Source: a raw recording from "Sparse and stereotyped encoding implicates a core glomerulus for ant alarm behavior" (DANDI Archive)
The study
The authors image odour-evoked calcium responses in the antennal lobe, the brain's first smell centre, of living clonal raider ants (Ooceraea biroi). They ask how alarm pheromones are represented across its glomeruli, and how alike this is between individuals.

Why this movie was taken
It is one of many recordings, from the unilateral alarm pheromone set; others use other alarm pheromones, general odorants or paraffin oil (negative control). It was not chosen for what it shows. A worker 97-104 days into adulthood expresses GCaMP6s in olfactory sensory neurons (ObirOrco-QF2, 15xQUAS-GCaMP6s); their axons end in the glomeruli, which brighten as calcium rises. The alarm pheromone 4-methyl-3-heptanone (3%) is given from 2.3 to 7.3 s. Right antennal lobe; up is lateral, right anterior, but the picture may be rotated or mirrored. Left: fluorescence, dim planes brightened. Right: largest dF/F among planes against the first two volumes, black 0% or less, white +150%; falls are not shown. Two-photon, 40 volumes about 1.2 s apart, 0 to 47.18 s; 0.385 µm per pixel. Maximum projection of 8 of 33 planes (35-140 µm deep), so depths overlap. Sideways shifts were corrected; movement or drift in depth can cause speckle, patches or bright edges. Bleaching was not corrected.

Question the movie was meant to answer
Does fluorescence in the antennal lobe change around the odour pulse, and if so where, when and for how long?

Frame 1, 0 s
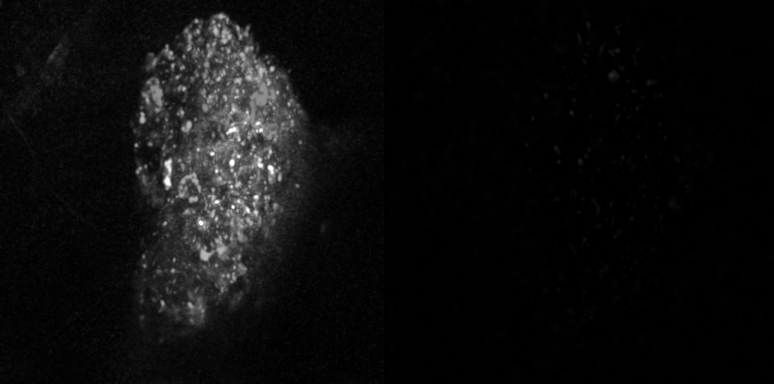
The antennal lobe is at rest, about two seconds before the alarm pheromone arrives. Olfactory sensory neurons in the antenna send their axons here, and those expressing the same odorant receptor generally converge on one glomerulus, where they synapse onto projection neurons and local interneurons. In clonal raider ants the lobe holds roughly 500 glomeruli. When an odorant opens the receptor-Orco channels, spikes travel down the axons and calcium enters their terminals, so GCaMP6s here reports sensory input to the lobe, not the output of projection neurons.

Resting GCaMP6s fluorescence already outlines an elongated lobe packed with axon terminals, uneven and studded with bright puncta. These may be dense or calcium-rich terminals, swellings or autofluorescent granules; brightness alone does not mean activity, and overlapping depths hide most glomerular borders. The dF/F map is almost empty, with only faint scattered specks and no glomerulus-sized patch. That is partly built in, because this volume helps define the baseline, and the specks probably reflect noise or slight movement.

The pulse of 4-methyl-3-heptanone, a ketone ants use to signal danger, will test whether calcium rises in a few glomeruli or many, and how long it stays raised.

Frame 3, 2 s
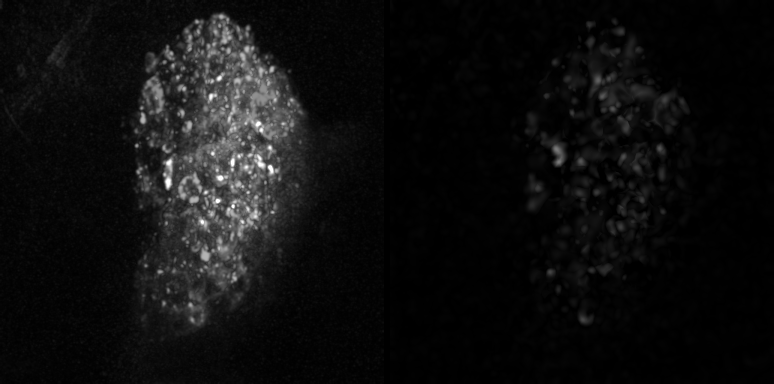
The lobe shifts just as the pulse is due to begin, and no clear odour response has emerged yet. Weak dF/F rises, absent a volume earlier, now cover most of the lobe as small spots, crescents and partial rings, with one brighter patch near an edge. Calcium entering the terminals of a responding receptor type should fill a glomerulus fairly evenly. Here, resting fluorescence is rearranged instead: some puncta and patches fade while ring-like outlines sharpen near the edge and at the narrow end, suggesting that the tissue moved in depth and different terminals came into the imaged planes.

The brain probably moved, perhaps through muscle contraction or haemolymph pumping; whether the ant was reacting to the odour cannot be told. This is also the first volume outside the baseline, so some contrast is expected. Early calcium entry in a few glomeruli, including the brighter patch, remains possible, since the volume falls close to odour onset. A real response should persist or grow in the same glomeruli.

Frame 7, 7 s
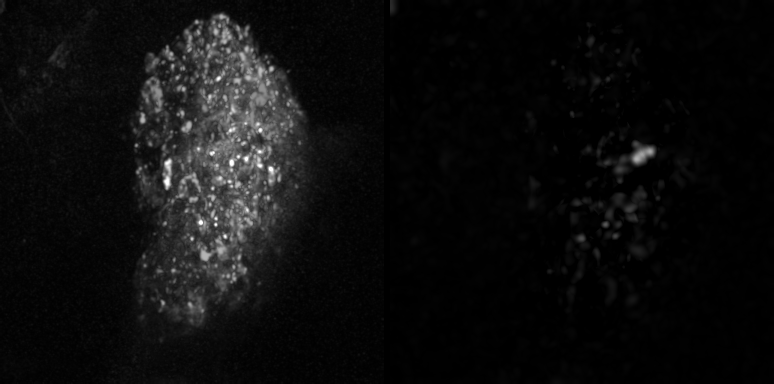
A small group of sensory terminals in the middle of the lobe is probably responding to the alarm pheromone. A weak patch appears there about 5 s and is already the strongest rise in the lobe at 6 s. By 7 s it is broader, with two or three adjoining parts, although its brightest point is slightly dimmer. This growth during the pulse fits receptor neurons firing and calcium entering their terminals in one glomerulus, or a few neighbours. The lag of roughly 3 s probably combines odour travel to the antenna with GCaMP6s's slow rise.

The widespread rings and spots behave differently: they hold much the same pattern until 6 s, then largely vanish together at 7 s, when the resting pattern returns close to its state before the pulse. The edge patch I left open as an early response goes with them, so displacement now explains it better. The central patch survives this return towards the baseline position, which strongly favours real calcium, and the shift may account for its slight dimming. The fainter cluster beside it, toward the narrow end, appears only with the shift and remains doubtful.

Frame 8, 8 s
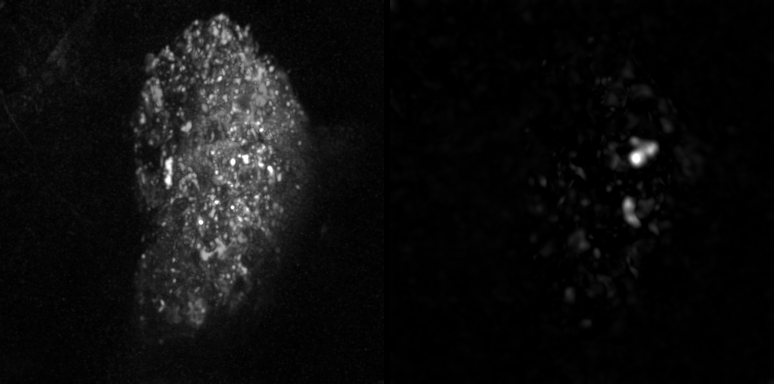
The central sensory terminals keep gaining calcium although the odour valve closed about a second ago. The same two or three adjoining parts are still active in the same places, and one now reaches the top of the dF/F scale, so its true rise may be larger. That persistence strengthens the case for a receptor-driven response in one glomerulus or a few neighbours. Lingering odour at the antenna, continued firing and GCaMP6s's slow kinetics could each carry the rise past the pulse.

A second, crescent-shaped patch strengthens toward the narrow end, where part of the doubtful cluster lay. The cluster's other spots mostly fade, so movement probably explains them. The crescent could be a glomerulus responding later or more weakly, but resting fluorescence around it also changes, so a depth shift may have revealed it. Most of the lobe shows only faint speckle, so the clear rise remains confined to very few sites.

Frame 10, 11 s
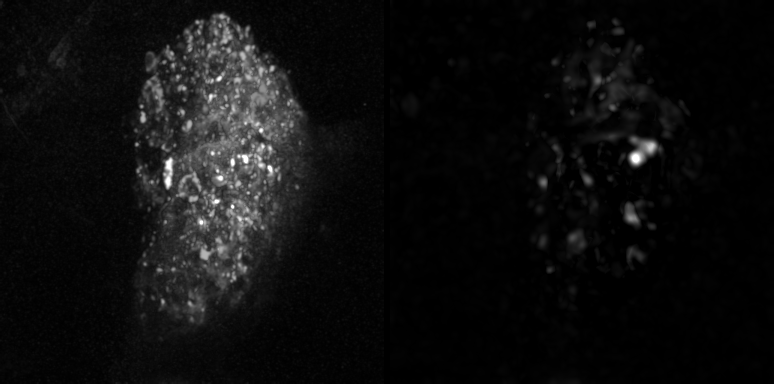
The central sensory terminals still hold high calcium almost 4 s after the pulse ended, and the response as a whole is largest about 10 s. The brightest part stays at the top of the dF/F scale, so a small rise or fall there would be hidden, but its neighbour climbs until 10 s and eases only slightly at 11 s, while the smallest part weakens by 11 s. GCaMP6s decays over a second or more, but so little decline suggests that calcium is still entering or clearing slowly, perhaps because odour lingers at the antenna or receptor neurons keep firing. In fruit fly receptor neurons, a 5 s odour pulse also releases calcium from stores inside the terminals as a delayed second component (PMC3226658), which could prolong the rise here too.

The crescent toward the narrow end holds at 10 s, then dims and changes shape at 11 s. Just then, weak, broad streaks and patches spread through the wide end, and resting fluorescence shows a faint band crossing the lobe. This looks more like another depth shift than many glomeruli being recruited late, so the crescent's dimming cannot be read as calcium recovery. The central patch has now outlasted a further shift, which strengthens the case for a real response.

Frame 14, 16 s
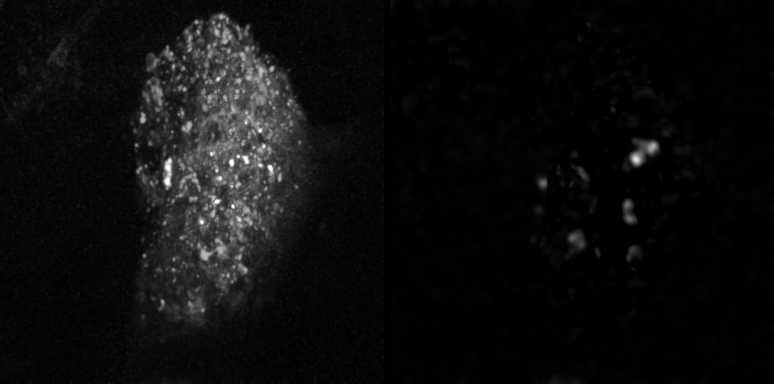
The central sensory terminals still hold raised calcium almost 9 s after the pulse, but recovery has probably begun. Their adjoining parts stay in place throughout, and the brightest part shrinks a little and weakens most at 16 s. That last step coincides with another tissue shift, so some of it may not be calcium clearance. The slow decline still outlasts what GCaMP6s decay alone should produce, which fits lingering odour, continued firing or slow calcium removal.

The weak streaks at the wide end fade, partly return, then nearly vanish at 16 s as resting fluorescence rearranges, so they follow tissue position and not odour. The crescent site keeps a wedge-shaped patch until 15 s, then splits into two lobes with that shift. A rise at this site across both tissue positions makes a weaker glomerular response more plausible, though its shape is unreliable. A few faint patches nearby, toward the narrow end, also persist; they could be weak responses or terminals still displaced from their baseline depth.

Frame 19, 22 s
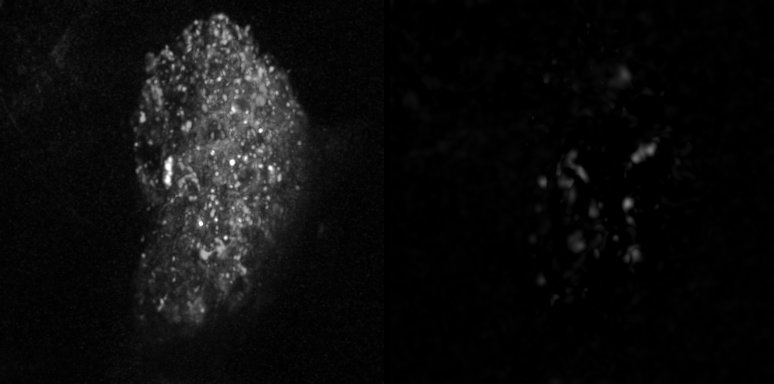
The central sensory terminals are clearing calcium, almost 15 s after the pulse, and this can now be partly separated from movement. The crescent site alternates between a two-lobed form (16, 18 and 21 s) and a wedge (17 and 19 s), as if the lobe rocks between two depths. When similar positions are compared, the central patch weakens from 16 to 18 to 21 s and from 17 to 19 s, so recovery is probably real, with a possible small contribution from bleaching. Its rebrightening at 17 s confirms that part of the drop at 16 s was positional. A nearby elongated streak does not decline in step, so displaced terminals explain it better.

At 22 s the tissue shifts again: resting puncta rearrange, new spots and a curved outline appear, and the central parts abruptly dim and merge. That last step cannot be read as sudden calcium removal. Yet the resting pattern now resembles that at 8 s, when the central patch was saturated, and its peak is well below that level, which independently supports clearance. The crescent fades within each position to 21 s, but its upper part then brightens with the shift into the strongest rise in the lobe, about three quarters of its 8 s level. A rise at this site that returns with the earlier position, reduced, makes a second, slowly recovering response more plausible. Weak wide-end patches come and go, as movement would produce.

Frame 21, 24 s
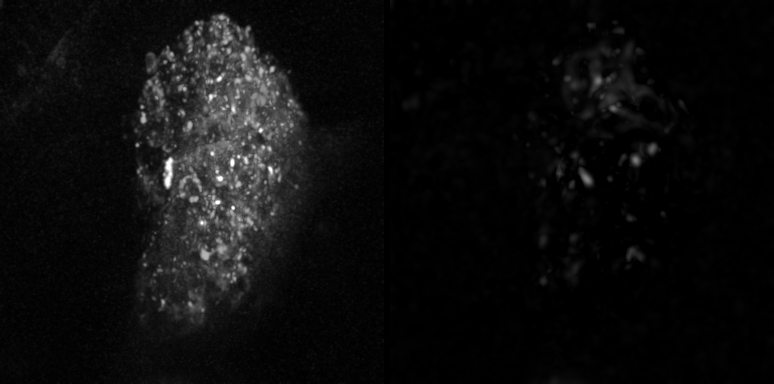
The central sensory terminals have lost much of their raised calcium but have not fully recovered, about 17 s after the pulse. The lobe stays at nearly the same depth from 22 to 23 s, and the central patch dims only slightly, so the abrupt drop at 22 s was not the start of a fast collapse in calcium. The upper part of the crescent also holds, and remains the strongest rise in the lobe.

At 24 s the tissue shifts again. The central patch separates into two distinct parts, the crescent's bright part disappears to leave one weak spot, and the curved outline and most of its companion spots vanish. Weak streaks spread through the wide end while a faint band crosses the lobe in resting fluorescence. A similar combination appeared at 11 s, suggesting a similar depth. The central terminals were then at the top of the dF/F scale and are now well below it, which supports real, slow clearance, although the match is inexact and bleaching may contribute. The crescent was also still clear at 11 s, so its weakness in a similar position suggests recovery there too, less securely.

The wide-end streaks' return with this shift again argues against late glomerular recruitment.

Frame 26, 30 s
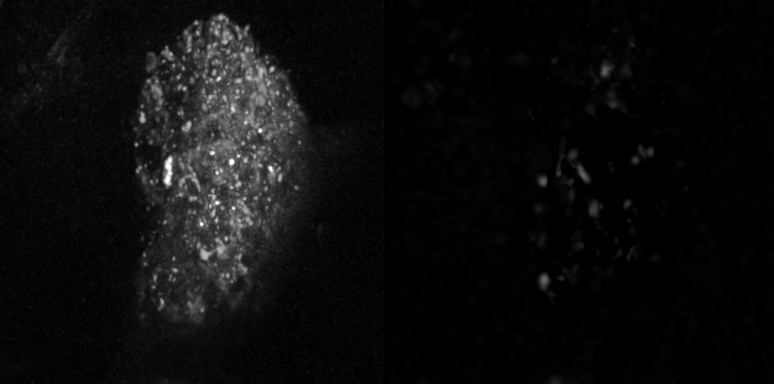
The central sensory terminals are now close to baseline, about 23 s after the alarm pheromone ended. One of their two parts rebrightens at 25 to 27 s as the tissue moves; the parts merge by 28 s, then shrink and dim to a weak remnant by 30 s. The elongated streak nearby fades much less, so general bleaching alone does not explain the loss. Calcium is probably still being pumped out of the terminals, but the changing outline shows that tissue position contributes too.

Several other patches appear in turn: one at the edge of the narrow end from 25 s, and a compact one in the narrow half that emerges at 27 s and peaks at 28 s. Both are already weaker by 30 s. A spot near the lobe edge, bright from about 10 s and nearly lost at 24 to 25 s, returns by 29 s, and a compact wide-end patch begins to rise at 28 s. Meanwhile the wide-end streaks fade and resting puncta rearrange, so depth movement probably brings different terminals into view. Spontaneous firing could also light a compact site, but such late, staggered rises are poor evidence of odour recruitment.

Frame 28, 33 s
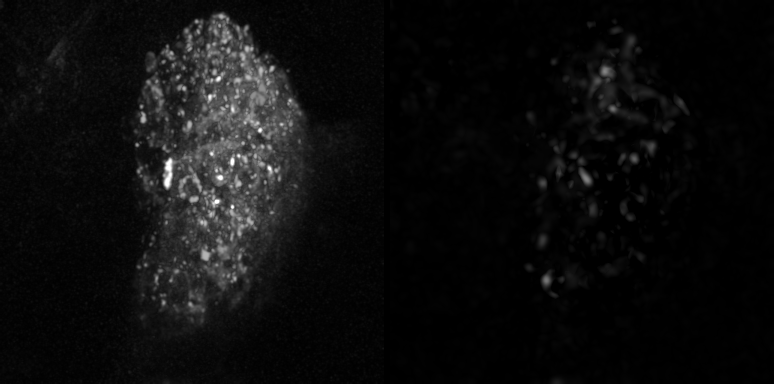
The central sensory terminals stay low about 26 s after the pulse, with no convincing second calcium rise. They are faint at 31 s, and two small spots at the site brighten weakly at 33 s, together with a shift of the tissue.

At that moment weak streaks spread through the wide end while a faint band crosses the lobe and a ring sharpens in resting fluorescence. The streaks and band recall 11 and 24 s, so this probably returns the lobe to a similar depth. The central response was saturated, then moderate, at those times and is now weak but not absent. This supports slow calcium clearance since 11 s, but the signal has fallen little since 24 s, so a small residual rise probably persists that the 30 s position made look smaller. Bleaching and an inexact match prevent a firmer estimate.

A compact wide-end site, already emerging at 28 s, brightens at 31 s, before the streaks return, then dims only slightly. It could be spontaneous firing or displaced terminals, but a rise that begins some 20 s after the pulse is weak evidence for an odour response. The elongated streak persists, so its signal still does not follow the central recovery.

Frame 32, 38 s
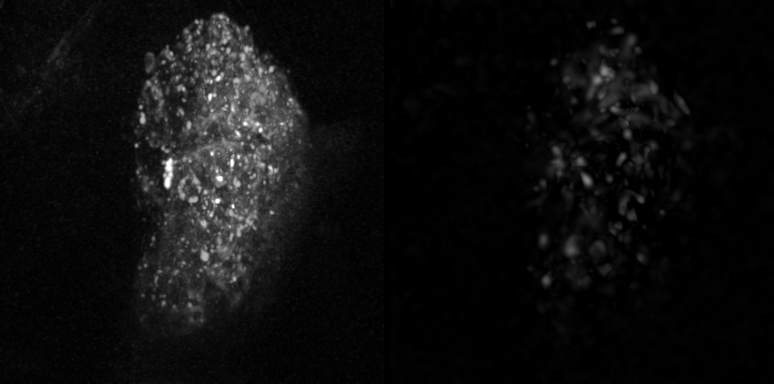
The sensory terminals that responded in the middle of the lobe remain quiet about 30 s after the alarm pheromone ended, with only small, weak spots around them and no rebound. Receptor neurons feeding this site have probably returned close to resting firing, though bleaching could hide a small residual rise.

The lobe itself is still moving. Wide-end streaks strengthen at 34 s, fade by 35 s and spread again at 38 s, when many small spots strengthen together and resting puncta rearrange. A hooked outline forms at the edge of the crescent site from 34 s, where a similar partial ring appeared at 4 s, before the crescent did. Its return with the changing tissue position makes displaced terminals likelier than a renewed response. Two rounded patches in the narrow half, faint at 36 s, also brighten at 38 s. Their size could suit glomeruli firing spontaneously, but the shared timing makes a depth shift likelier than late recruitment by the odour.

The compact wide-end site stays raised throughout. Like the steady elongated streak, it may mark terminals displaced from their baseline depth; sustained spontaneous firing remains possible.

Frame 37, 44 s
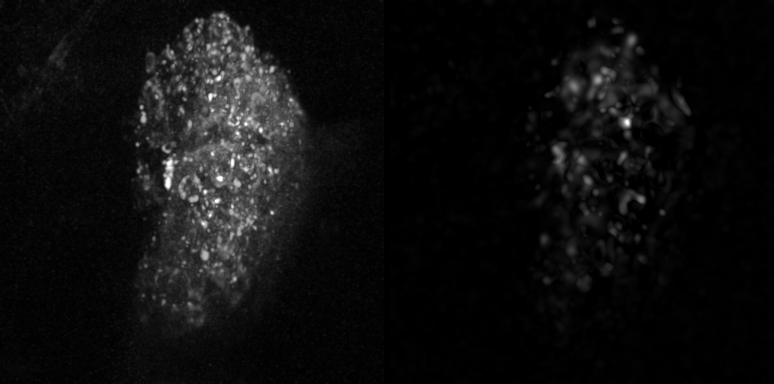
The alarm pheromone response shows no clear return, nearly 37 s after the pulse, but one very small site between the wide end and the middle of the lobe brightens strongly. It is faint at 38 s, stands out at 39 s and reaches the top of the dF/F scale by 42 to 44 s. Axon terminals firing spontaneously could produce this, but the site is only about 3 µm across, smaller than a typical glomerulus, and a sharp-edged region without any rise opens beside it. A punctum or dense terminal sliding into an imaged plane therefore seems likelier than a delayed odour response.

The surrounding tissue supports this. Many sites jump together at 39 s and partly subside at 40 s, so the small site appears with an abrupt displacement; slower drift follows. The edge patch and the hooked outline beside the crescent site, both raised before the lobe came back near its starting position at 7 s, now brighten again where they were, and the resting pattern resembles those early volumes more than the resting baseline. Much of this late rise therefore probably repeats that displacement. A broad patch in the wide end strengthens from 42 s, while the two rounded patches in the narrow half weaken and the elongated streak dims a little and shortens.

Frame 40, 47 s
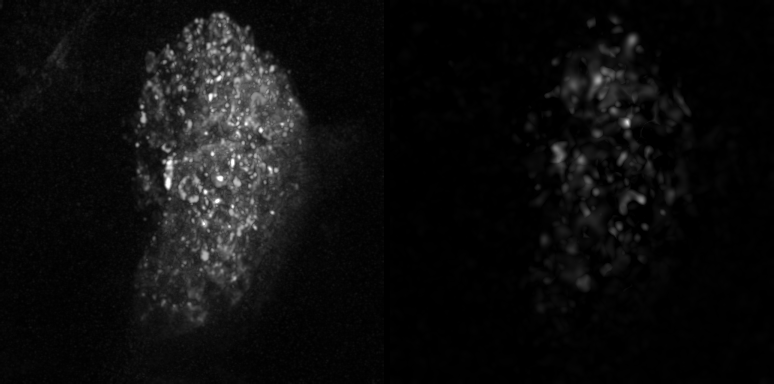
The lobe ends the recording without a renewed odour response, almost 40 s after the alarm pheromone stopped. The very small bright site dims modestly by 47 s while keeping its place and its sharp-edged neighbour. The broad wide-end patch also weakens, and most other spots hold their shapes, including the hooked patch beside the crescent site. Tissue depth is therefore probably steadier now, but still displaced from baseline. Slow drift or a little calcium clearance could explain the dimming, and these frames cannot separate them.

Over the whole movie, the best-supported response is in the sensory terminals of one glomerulus, or a few neighbours, in the middle of the lobe. Their calcium rises from about 5 s, stays high beyond the pulse, is low by 30 s and leaves only a weak trace at 33 s. The crescent is a probable second site, less certain from this movie alone because its shape follows tissue position. In another recording from the same ant with the same odour, both sites brighten again in matching places. Sparse input also fits earlier work, in which this pheromone activated a median of only two responding regions in 60-day-old workers (PMC11265976). Movement could still hide weak responses, only some depths are shown, and odour specificity is not tested here.

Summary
Olfactory sensory neurons carry odour signals from the antenna to glomeruli in the antennal lobe, where GCaMP6s reports calcium in their axon terminals. At 0 s the lobe is at rest. After 4-methyl-3-heptanone arrives, calcium probably rises in a small group of terminals in the middle of the lobe, weakly at 5 s and as the strongest rise in the lobe from 6 s. One part reaches the top of the dF/F scale at 8 s, and the response as a whole is largest about 10 s. Recovery is slow: the brightest part is roughly halved by 19 to 21 s, moderate at 22 s and low by 30 s, with a weak trace when the lobe shifts at 33 s and no clear return by 47 s. Odour lingering at the antenna, continued firing, release from internal stores or slow calcium removal could each prolong it. A crescent-shaped site toward the narrow end brightens from about 8 s and probably responds too. It is the strongest rise at 22 to 23 s, when the lobe lies near its 8 s position. The lobe moves repeatedly, and the displacement of 2 to 6 s partly recurs from 33 s and most strongly from 39 s, which probably explains most of the scattered late patches.

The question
The movie answers partly. Fluorescence does change around the pulse, most convincingly in one glomerulus, or a few neighbours, in the middle of the lobe. The rise is absent at 0 s, starts about 5 s, is strong at 8 s, is clearly reduced by 22 s and is low by 30 s, with a small residue at 33 s. It therefore outlasts the pulse by roughly 20 s. It persists at 7 s, when the lobe lies close to its starting position and most other rises disappear, so displacement does not easily explain it. The crescent at 8 s is a probable second site, but its shape follows tissue position. A second recording from the same ant with the same odour brightens both sites in matching places, which supports them both. Movement blurs the exact duration, and saturation hides the peak. Weak responses could be masked, and decreases and depths outside the eight planes are not shown. Without the paraffin oil control, the movie cannot prove that the pheromone itself caused the rise. Few responding sites would agree with earlier work, where 4-methyl-3-heptanone activated a median of two responding regions in 60-day-old workers (PMC11265976).

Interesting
1. The central terminals stay active long after the pulse. A persistent signal could keep an ant alert after a brief alarm. I am fairly sure of the slow decline, but not of its cause. In fruit fly terminals, a 5 s odour pulse adds a delayed component from internal calcium stores (PMC3226658). Measuring odour at the antenna with a photoionisation detector while recording receptor neuron spikes, and blocking store release, would separate lingering odour, continued firing and stored calcium.

2. The central patch has two or three adjoining parts of unequal strength, and the smallest weakens first, by 11 s. They could be neighbouring glomeruli with different receptors, or regions of one glomerulus. Confidence is low, because depths overlap and the tissue moves. Plane-by-plane analysis, a glomerular boundary stain and a range of concentrations would help.

3. The lobe leaves its resting position at 2 s, as the odour starts, and returns close to it at 7 s, as the odour stops. Muscle contraction during an alarm reaction, or a change in airflow, could move the brain. Shifts also occur much later, and a second trial in this ant does not return in the same way at the end of the pulse, so coincidence is likely. Filming the antennae and body during repeated pheromone and paraffin oil trials would test this.

